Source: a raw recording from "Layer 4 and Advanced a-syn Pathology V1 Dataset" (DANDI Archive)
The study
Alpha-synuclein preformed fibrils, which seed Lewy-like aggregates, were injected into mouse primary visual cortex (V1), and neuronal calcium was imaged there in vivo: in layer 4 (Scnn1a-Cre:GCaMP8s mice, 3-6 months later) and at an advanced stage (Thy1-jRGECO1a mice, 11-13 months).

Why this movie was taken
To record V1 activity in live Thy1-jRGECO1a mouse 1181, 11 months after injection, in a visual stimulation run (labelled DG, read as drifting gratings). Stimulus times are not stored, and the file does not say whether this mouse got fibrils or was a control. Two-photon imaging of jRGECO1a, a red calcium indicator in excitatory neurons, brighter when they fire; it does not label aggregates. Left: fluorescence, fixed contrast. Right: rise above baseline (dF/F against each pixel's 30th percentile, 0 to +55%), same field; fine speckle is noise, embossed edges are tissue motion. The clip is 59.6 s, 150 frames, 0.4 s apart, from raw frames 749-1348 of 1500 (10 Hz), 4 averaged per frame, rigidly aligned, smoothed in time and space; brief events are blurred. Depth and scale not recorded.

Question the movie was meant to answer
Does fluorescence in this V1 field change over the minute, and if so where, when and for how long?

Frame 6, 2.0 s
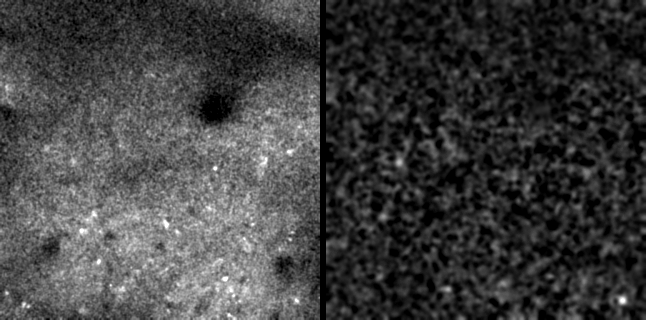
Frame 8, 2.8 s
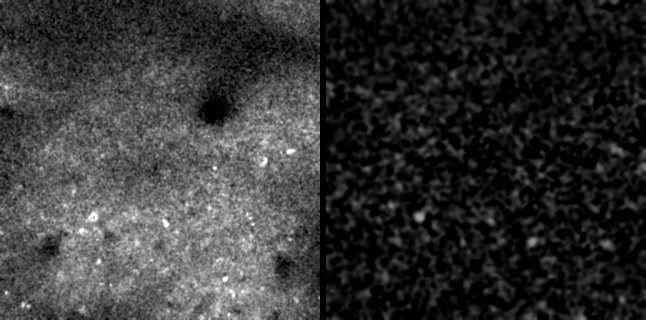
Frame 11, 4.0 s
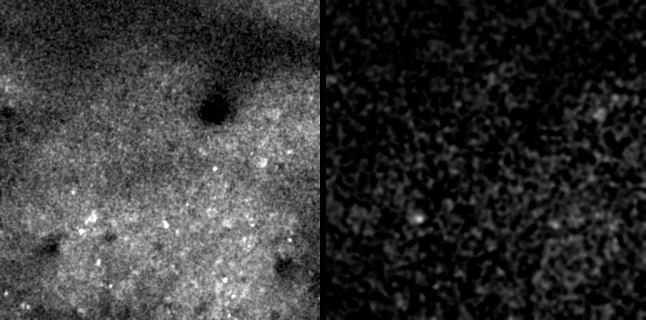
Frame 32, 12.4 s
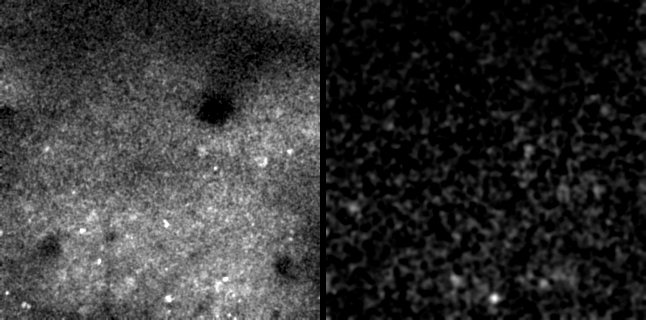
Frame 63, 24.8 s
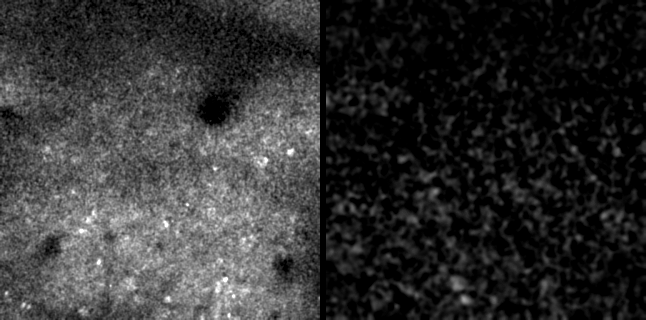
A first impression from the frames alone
Two lift-locked sites join largely different subsets of cycles. Frames: a compact site near the far edge returns at one place at 1.6 to 2.0, 10.0, 13.6, 18.4, 42.4 and 45.6 s, each close to a field-wide lift. The site toward the shadowed region rises near 6, 18, 26, 30, 38, 50 and 58 s. In the frames available they share only the lift at 18 s. The notes described these sites singly and did not compare their cycles. Inference: if the cycles are different grating directions, this is what two small neurons or processes with different tuning would do. A single depth shift repeated identically each cycle would bring both up together. Variable shifts could still separate them.

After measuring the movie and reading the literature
One spot answers every stimulus, another picks favourites
In mouse visual cortex, two tiny bright spots both light up in step with a 4-second cycle, probably the visual stimulus: one answers in 15 of 15 cycles about equally, the other answers strongly in 7 of 15, and those 7 are shared rather than separate as first thought.

The test that would settle tuning, alignment to logged grating directions, cannot be run: stimulus times are not stored. What can be tested is whether two small calcium sites in visual cortex join different cycles. They do not. The field brightens every 4 s, fifteen times in the minute. Site A, near the bottom edge, brightens in 15 of 15 cycles by 15-26% above its surroundings. Site B, towards the dark vessel, brightens strongly in 7 of 15, at 6, 18, 26, 30, 38, 50 and 58 s, as the reader listed. A is present in all seven. The reader saw A in few cycles because the montage omitted frames (inference). Only A and B, of 143 contrast-selected spots, reach 14 cycles; the average is 0.8.

Against a stronger statement: B's weak signal in the other eight cycles survives simple local subtraction (13-15 of 15 cycles) but not regression (7-8 of 15). It may be residual neuropil. "Both sites in most cycles" is therefore not settled for B; the overlap with A is.

The sites differ in gain. A's variation across cycles is no more than noise (F 1.5, p 0.22); B's is far more (F 12.2, p <0.0001, significant in 9 of 9 variants).

The cycle is very probably the stimulus clock. From recording start, its phase is the same (0.76-0.84 s modulo 4 s) in 4 of 5 grating runs, from three mice; one differs at field level, and the spontaneous run has no strongly locked site. B's amplitudes repeat eight cycles later (r = 0.84, 7 pairs, p = 0.011; 0.018 allowing other lags). The twelve most locked sites here do too (p = 0.011), and so does mouse 1165 (z = 4.0 over 80 sites; p = 0.008 in the top twelve). Three other grating runs do not, nor does the wider population of this movie (0.05, p 0.10). I infer, without direct test, eight directions in a fixed order, with B direction- or orientation-selective.

Residual shifts are below half a pixel, and B follows neither shift nor image components; A's small variation follows one component, so slight depth change may contribute. Averaging and smoothing broaden events but cannot make these periods.

This is ordinary. Thy1-jRGECO1a mice show tuned subsets of V1 cells with eight-direction gratings (PMC6181368), and V1 boutons range from selective to poorly selective (PMC8918919). Nothing of principle is new. A flat-beside-graded pair appears in 2 of 5 other movies. Injection status is not recorded, so fibrils cannot be invoked; no source paper was found.

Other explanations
1. Variable axial shift gating B's visibility (10%). For: depth not tracked; A's small variation correlates with one image component (r = 0.76, one of 12 tests, uncorrected). Against: B follows neither residual shift, image similarity nor six image components (|r| <=0.44), nor the field lift (r = -0.04); it repeats at lag 8.
2. Trial-to-trial unreliability of B with chance repetition (15%). For: 7 pairs; three grating runs show no repeat. Against: B's variance exceeds noise in 9 of 9 variants; lag-8 repeat also across 509.
3. Neuropil bleed-through (3% as the main source). For: the field lifts every cycle, and B's weak cycles vanish under regression, so they may be residual neuropil. Against: 143 contrast-selected spots join 0.8 cycles on average; A and B amplitudes do not track the field (r = -0.16, -0.04).
4. Screen light leak (1%): would not be compact and site-specific.
5. Mutually exclusive tuning, as first written (<2%): A is present in 7 of 7 strong B cycles.
6. Fibril effect: untestable, injection status not stored.

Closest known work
Nearest: PMC6181368 (opened in passages): Thy1-jRGECO1a V1 imaged with 1 Hz gratings in 8 directions; subsets of cells show tuned responses. Same: indicator line family, area, stimulus class, selective responses. Differs: identified somata, known stimuli, anaesthetised, healthy. Left as new: nothing of principle, only one more unlabelled pair.
PMC8918919 (opened in passages): LGN and LPN boutons in V1 to 12 grating directions; selective and poorly selective boutons, layer 4 LGN boutons least selective. Differs: thalamic GCaMP6s axons.
PMC5519560 (opened in passages): reliable visually driven neuropil responses in mouse V1; fits the field-wide lift. Differs: layer 2/3, other indicators.
PMC6448874 (opened in passages): 8-direction gratings; 133 of 488 V1 neurons classed as tuned by two-photon. Differs: random order, 8 s trials, somata.
PMC8643497 (opened in passages): fibril-seeded mice, hyperreactivity in S1. Differs: no V1 or gratings.

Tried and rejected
Could not be run: stimulus-direction alignment, raw 10 Hz traces, axial position, fibril versus control.
Went against my reading: regression of the annulus cuts B to 7-8 of 15 cycles; lag-8 repeat absent in sites C, D, E, F, weak across the main movie (0.05, z 0.8 over 80 sites; p 0.10 over 134), absent in 550, 669, 663; A correlates with one image component across cycles; 8 equally locked sites in this movie are off-phase, unexplained.
Rejected: site x296,y300 as "far edge" (times do not match). Negative lag-1 values in detrended data also occur at the off-phase and come from detrending. A's own lag-8 repeat varies from -0.28 to 0.71 with ROI and method and is not claimed.
Processing: 4-frame averaging, 1-2-1 smoothing and spatial blur widen events and may merge neighbouring structures, so timing finer than about 0.8 s and site identity are not claimed. They cannot create a 4 s or 32 s period. The 30th-percentile baseline sets amplitude scale, not the cycle pattern. The reader's misses came from the montage leaving out frames. The 59.6 s excerpt limits the repeat to 7 pairs.

